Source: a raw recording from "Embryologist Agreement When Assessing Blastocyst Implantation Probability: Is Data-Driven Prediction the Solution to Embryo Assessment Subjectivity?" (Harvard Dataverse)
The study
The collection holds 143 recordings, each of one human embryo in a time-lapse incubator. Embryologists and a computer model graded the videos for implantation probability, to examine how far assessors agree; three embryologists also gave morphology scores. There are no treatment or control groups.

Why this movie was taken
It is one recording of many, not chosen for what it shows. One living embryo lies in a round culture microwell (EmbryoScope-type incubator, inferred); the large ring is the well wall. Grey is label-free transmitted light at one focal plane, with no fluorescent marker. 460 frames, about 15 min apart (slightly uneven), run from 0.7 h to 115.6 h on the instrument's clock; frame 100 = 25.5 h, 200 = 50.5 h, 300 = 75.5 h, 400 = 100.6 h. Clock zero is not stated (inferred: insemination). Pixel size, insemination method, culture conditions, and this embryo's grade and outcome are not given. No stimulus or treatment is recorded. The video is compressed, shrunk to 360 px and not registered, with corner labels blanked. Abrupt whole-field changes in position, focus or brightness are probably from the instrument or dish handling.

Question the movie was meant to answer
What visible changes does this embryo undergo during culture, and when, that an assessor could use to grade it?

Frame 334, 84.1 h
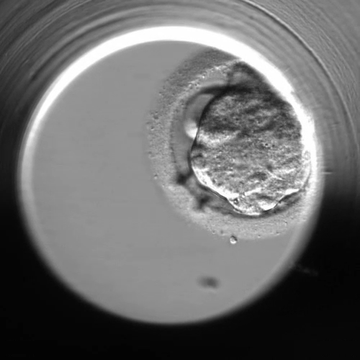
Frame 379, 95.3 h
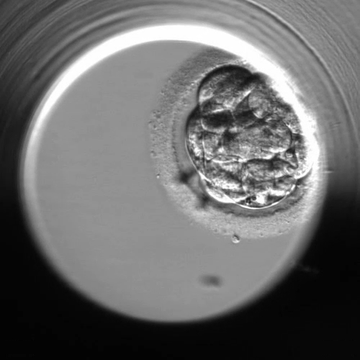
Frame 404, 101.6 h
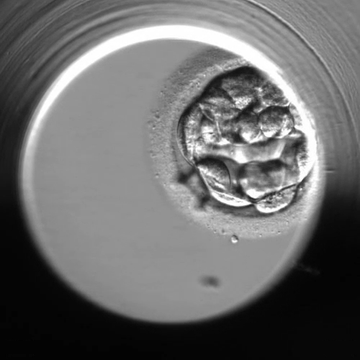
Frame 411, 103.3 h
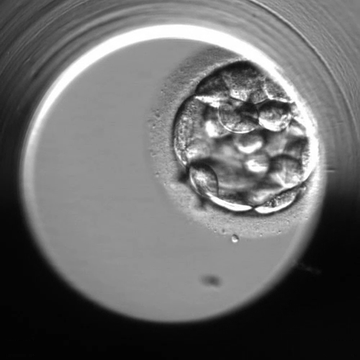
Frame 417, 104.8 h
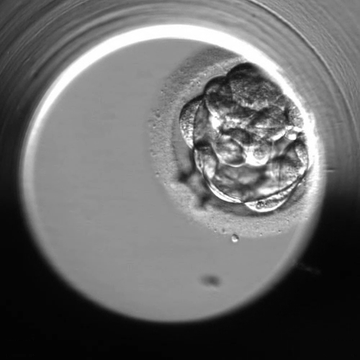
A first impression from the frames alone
The inclusion in the pale body is almost as wide as a zygotic pronucleus. Seen: at 89.3 h the pale body holds a sharp-rimmed, slightly darker disc filling over half its width. In close-ups that appear to share one scale, I judge by eye that the disc is only slightly narrower than a pronucleus at 20.2 h. Established: nuclei generally shrink as cleavage makes cells smaller. Inference: a normal diploid morula nucleus should be clearly smaller, so this disc is more likely a vacuole, an engulfed fragment or cell, or an enlarged (possibly polyploid) nucleus. The notes offered 'nucleus or vacuole' without using its size.

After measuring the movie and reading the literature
Large clear disc in an outlying morula cell
On day 4, one pale cell at the edge of one human embryo briefly showed a round disc about 85% as wide as the egg's pronuclei; its size is measured, but whether it is a fluid vacuole (more likely) or an enlarged nucleus could not be tested.

The decisive test is missing: there is no DNA, lamin or membrane stain and no second focal plane, so what the disc is remains inferred. What follows concerns one disc in one cell of one embryo.

While the embryo compacted into a morula, a pale cell bulged on its upper, open-well side. An arc appeared inside it from about frame 346 and became a complete sharp-rimmed disc in frames 353-359. The pale cell was visible by about frames 274-278, but its parentage could not be followed.

The first reader judged the disc only slightly narrower than a pronucleus. Six of seven frames give 27-32 px, mean 29, against about 33-35 px for the two pronuclei, a ratio near 0.85. One 4-cell nucleus measures 21-26 px. A later ordinary nucleus candidate gives 17 px in one frame but 23 px in poor fits of another. The disc therefore looks too large for an ordinary day 4 nucleus, though the control at that stage is thin.

Of the reader's three alternatives, an engulfed cell or dense fragment is disfavoured. The disc is bright above, as pronuclei are, while a blastomere is bright below; the disc is optically thinner than its surroundings.

Vacuole and enlarged nucleus remain. For a vacuole: its edge is about 1.75 times as strong as this embryo's pronuclei, near the ratio of about 2 between three vacuoles and two pronuclei in the PVPT_1122 zygote, and it lacks nucleolus-like dots. Against: the ordinary nucleus candidate at frame 297 has an equally strong edge of the same polarity, several control fits are weak, and no other nucleus was seen in the cell. I put vacuole at about 50% and enlarged nucleus at about 33%.

Could imaging have produced it? Drift and repeated frames are excluded. Compression and the 500 to 360 px shrinking could blur the rim by a pixel or so (inference) but not create a circle lasting seven frames. A single focal plane could overlay a separate body; the disc's staying inside the moving cell argues against this without excluding it. Paleness may partly be focus.

No comparable disc was noticed in sampled frames of 0 of 3 other movies; the automatic scan failed its positive control, so absence is unproved.

The record is silent and the source paper was unavailable. The nearest paper opened, PMC9627164, found day 3-4 vacuoles in 796 of 5,703 human embryos, mostly in cells left out of compaction. What is left as new is a size comparison in one embryo.

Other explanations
1) Enlarged nucleus (polyploid or swollen), about 33%. For: polarity, roundness, near-pronuclear size, no other nucleus seen, and edge strength equal to the frame 297 nucleus candidate. Against: at least as wide as or wider than the 4-cell nucleus (27-32 versus 21-26 px), no nucleolus-like dots.
2) Pocket of outside fluid, early cavity space, or a separate body overlapping in projection, about 9%. For: low density, one focal plane. Against: the disc stayed inside the pale body's outline in frames 353-359 while the body moved.
3) Ordinary diploid nucleus, about 5%. Against: size; but the size control for this stage is one usable frame and the 23 px fits of frame 299 would narrow the gap.
4) Engulfed cell or dense fragment, about 3%. Against: opposite shading expected, as in the blastomere at frames 210 and 240 and the small body at frames 382 and 386. Both controls are small in number.

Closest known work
PMC9627164 (opened): vacuoles first appearing on days 3-4 in 796 of 5,703 human embryos (13.95%), maximum size 5-86 um; in 480 of 600 compacting vacuole-positive embryos the vacuole-containing cells stayed out of, or were extruded from, compaction. Same: human embryo, day 4, time-lapse, round inclusion in a cell beside the compacted mass, similar size. Differs: the passages read do not compare inclusion with pronucleus width or use shading polarity. Left as new: only that measurement in one embryo, with identity unproved.
PMC7022257 (abstract in search only): says some human, bovine and mouse IVF embryos with vacuoles can reach blastocyst; its own study is of cat embryos.
PMC5982554 (abstract in search only): blastomeres with no apparent nuclei on days 2-3; bears on the nucleus rival only.

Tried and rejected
An unsigned edge fit locked onto mixed edges and gave a disc of 23-34 px. A rim-ridge fit gave visibly wrong circles on lower rims and 4-cell nuclei, with disc values of 18-39 px across frames. Neither is used. Disc fits in frames 349-352, 360 and 361 were unstable (22-38 px, mixed polarity) because the disc is partly hidden. Fits of the whole pale body failed, so its size is by eye. The blastomere fit at frame 160 had low R2 (0.18) and the small sphere outside the zona gave no usable polarity. The apparent fall from 32 to 27-28 px in 1.5 h is not claimed: focus and cell shape change with it. The scan of other movies failed its positive control. The body at frames 382-390 is not taken to be the same disc, as its shading is opposite. Searches for human nuclear diameters by stage gave no usable measurement.

